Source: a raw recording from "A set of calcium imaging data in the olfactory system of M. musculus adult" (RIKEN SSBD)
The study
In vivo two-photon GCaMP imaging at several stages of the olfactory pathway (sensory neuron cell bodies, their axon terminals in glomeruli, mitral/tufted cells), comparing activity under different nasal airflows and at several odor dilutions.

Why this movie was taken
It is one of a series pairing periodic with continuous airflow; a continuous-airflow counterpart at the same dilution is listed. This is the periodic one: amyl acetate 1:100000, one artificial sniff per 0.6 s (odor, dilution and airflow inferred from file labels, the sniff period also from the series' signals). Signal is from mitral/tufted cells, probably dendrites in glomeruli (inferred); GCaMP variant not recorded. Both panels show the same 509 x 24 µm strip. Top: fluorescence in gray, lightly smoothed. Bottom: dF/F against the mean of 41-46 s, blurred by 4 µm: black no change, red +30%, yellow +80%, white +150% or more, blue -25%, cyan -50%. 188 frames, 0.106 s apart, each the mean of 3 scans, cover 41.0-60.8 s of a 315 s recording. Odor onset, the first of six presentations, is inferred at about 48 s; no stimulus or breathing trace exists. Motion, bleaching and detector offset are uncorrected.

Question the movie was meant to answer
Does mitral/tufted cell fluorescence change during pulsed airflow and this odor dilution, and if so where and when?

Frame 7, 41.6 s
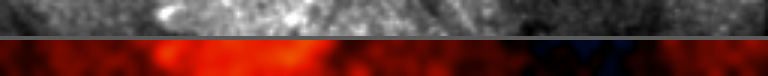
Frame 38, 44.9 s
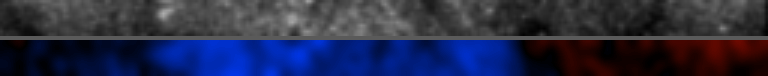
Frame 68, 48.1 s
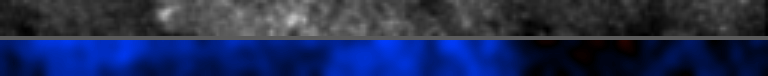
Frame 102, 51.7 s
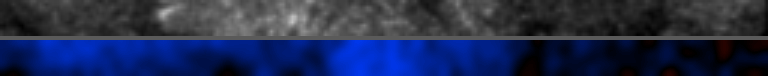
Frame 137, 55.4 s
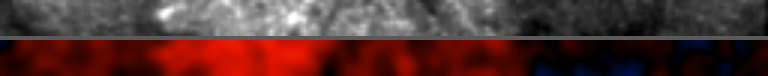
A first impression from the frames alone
Odor suppression skips the nearest glomerulus-sized compartments: the middle neuropil is silenced while the lead stretch, between it and the excited flank, keeps bursting. Seen: at 48.8 and 49.5 s the flank and far end are strongly excited and the middle neuropil is well below average. The lead stretch, which touches both flank and middle, still peaks near its usual +30-35%, and the patch on the middle's other side is at or above average at 49.5 s. The suppressed area is trapezoidal, and its slanted edge follows the oblique dark gap in the raw image, so it follows an anatomical border. Inference: inhibition that simply weakens with distance from the excited flank should hit the lead stretch first. The pattern fits selective interglomerular inhibition, or odor reducing release from the middle's own sensory neurons, perhaps by odor acting as an inverse agonist on receptors that also carry the airflow response. Which one applies is unknown.

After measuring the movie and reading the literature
An odor silences one compartment, sparing nearer neighbor
In one recorded field, two sniffs of a dilute odor pushed down the air-driven activity of one glomerulus-sized patch of smell-relay tissue, while the neighboring patch between it and a strongly excited area kept responding almost as usual.

What could not be tested comes first. The other five odor presentations and other dilutions are not in the files, sensory terminals were not imaged and nothing was blocked. This is one field, with one presentation in each of two recordings.

Every 0.6 s an air pulse makes much of this mitral/tufted neuropil brighten and fade. When odor arrives at about 48.7 s, for two sniffs, the left flank and far right end light up. A middle compartment about 60 µm wide does the opposite: its sniff peaks drop from about +0.32 to -0.24 and -0.19. In 2 of 2 odor sniffs the peak is below all 30 other cycles. By the third sniff it has recovered. It is not fully silenced: a third to 60% of the sniff modulation remains, and only the second trough is the lowest of all.

The lead stretch lies between excited flank and suppressed middle. Its peaks and amplitude stay in the range of the other cycles, in each of its thirds; if anything its mean is slightly raised (+0.020, z 2.4). The patch beyond is spared too. Edges are sharp, and the result is the same in three row bands.

The continuous-airflow movie agrees, weakly. With timing fixed by the flank and by the first movie, the middle's fit exceeds all 140 other positions and its mean is below all 143, while the lead shows nothing. Positions overlap, so the effective number is about 10. The whole-window mean is not significant, and the patch may dip briefly as well (4 of 140).

Could processing do this? Frames average three scans, which blurs timing under 0.1 s but cannot create a regional fall. The excerpt is 20 s of 315 s, so recurrence is untested. The strip is a 24 µm slice of one plane: hidden glomeruli could be the real source, so distance from the source is unknown. Shifts are at most half a display pixel.

Distance-graded inhibition from the flank alone does not fit this strip. Selective inhibition within the bulb is my preferred cause; reduced input from the middle's own sensory neurons is a live rival, and a lead that resists broad inhibition is another. The far end starts after the suppression, so it is an unlikely first source.

The kind is known. The nearest paper opened describes inhibited glomerular neuropil; another maps sparse, distance-independent inhibition, with a contrary result in a third. A 2016 paper on selective interglomerular inhibition and the likely source paper could not be opened. What is left is a clean single example: airflow-driven activity suppressed in one unit and kept in a nearer one.

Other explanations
1. Odor lowers the output of the middle's own sensory neurons (e.g. inverse agonism on a receptor that carries the airflow response); about 30%. For: selectivity is automatic; suppression is larger when pulsed flow drives the middle harder, though any inhibition shows better on a higher baseline. Against: nothing direct. Homma et al. found no inhibited signals in terminal recordings then published, but Zak et al. report inhibitory responses in sensory glomeruli. Undecided.
2. Distance-graded inhibition from the flank alone; about 5%. Against: lead third touching the flank is unchanged. A hidden source nearest the middle, outside this 24 µm strip or in depth, remains possible and is not excluded.
3. Broad inhibition that the lead resists, or that is cancelled there by odor excitation; about 12%. For: lead has the strongest and earliest sniff response (amplitude 0.27 against 0.19, about 0.07 s earlier), is slightly raised (+0.020, z 2.4), and the patch may dip briefly under continuous flow. Against: patch has the middle's amplitude and phase and is spared under pulsed flow; lead mean and amplitude stay in range.
4. Motion, focus, bleaching, averaging or display; under 3%. Shifts at most 0.5 display pixel, neighbors unchanged, all row bands agree.

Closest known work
Nearest opened: PMC3578271 (Homma 2013, passages): odor-inhibited calcium signals in mouse glomerular neuropil, with inhibited cells within 20 µm. Same: inhibited glomerular unit beside odor-excited ones. Differs: synthetic dye and no artificial airflow drive; no spared intervening neighbor in the passages read.
PMC6367436 (2019, passages): sparse, randomly placed inhibitory glomeruli, no distance dependence to 1 mm, proximal cells inhibited differently. Same selectivity rule; differs: optogenetic spots and electrodes.
PMC4801895 (2016, passages): inhomogeneous but distance-dependent inhibition; contrary case.
PMC11908152 (2025 preprint, passages): suppressed mitral/tufted glomeruli, stronger with more excitation; no spatial rule in passages read.
PMC6597857 (2019, passages): inhalation-linked odor suppression in single mitral/tufted cells under artificial inhalation.
PMC7335155 (2020, passages): antagonism and inhibitory responses in sensory input; bears on rival 1.
Not opened: Economo 2016, PMC6474342 (not in the collection), whose title is selective inhibition among glomeruli, probably the nearest of all; Inagaki 2020, on inhibition in sensory neurons.
Left as new: only this example, in which airflow-driven sniff activity of one unit is pushed down by odor while a nearer unit's is kept.

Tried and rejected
Rejected: repeated frames and saturation; motion; display scaling; scattered flank light masking a fall in the lead (change flat at about +0.04 across it, amplitude in range); edge or row artefact (all three row bands agree); far end as first source. Results against my reading: whole-window mean in continuous movie not significant; patch template 4 of 140 there; lead slightly raised; only one of two odor troughs below every other cycle. Withdrawn as evidence: the two-dip test, chosen after looking, replaced by the two fixed tests of a check. Ten searches did not find the source.

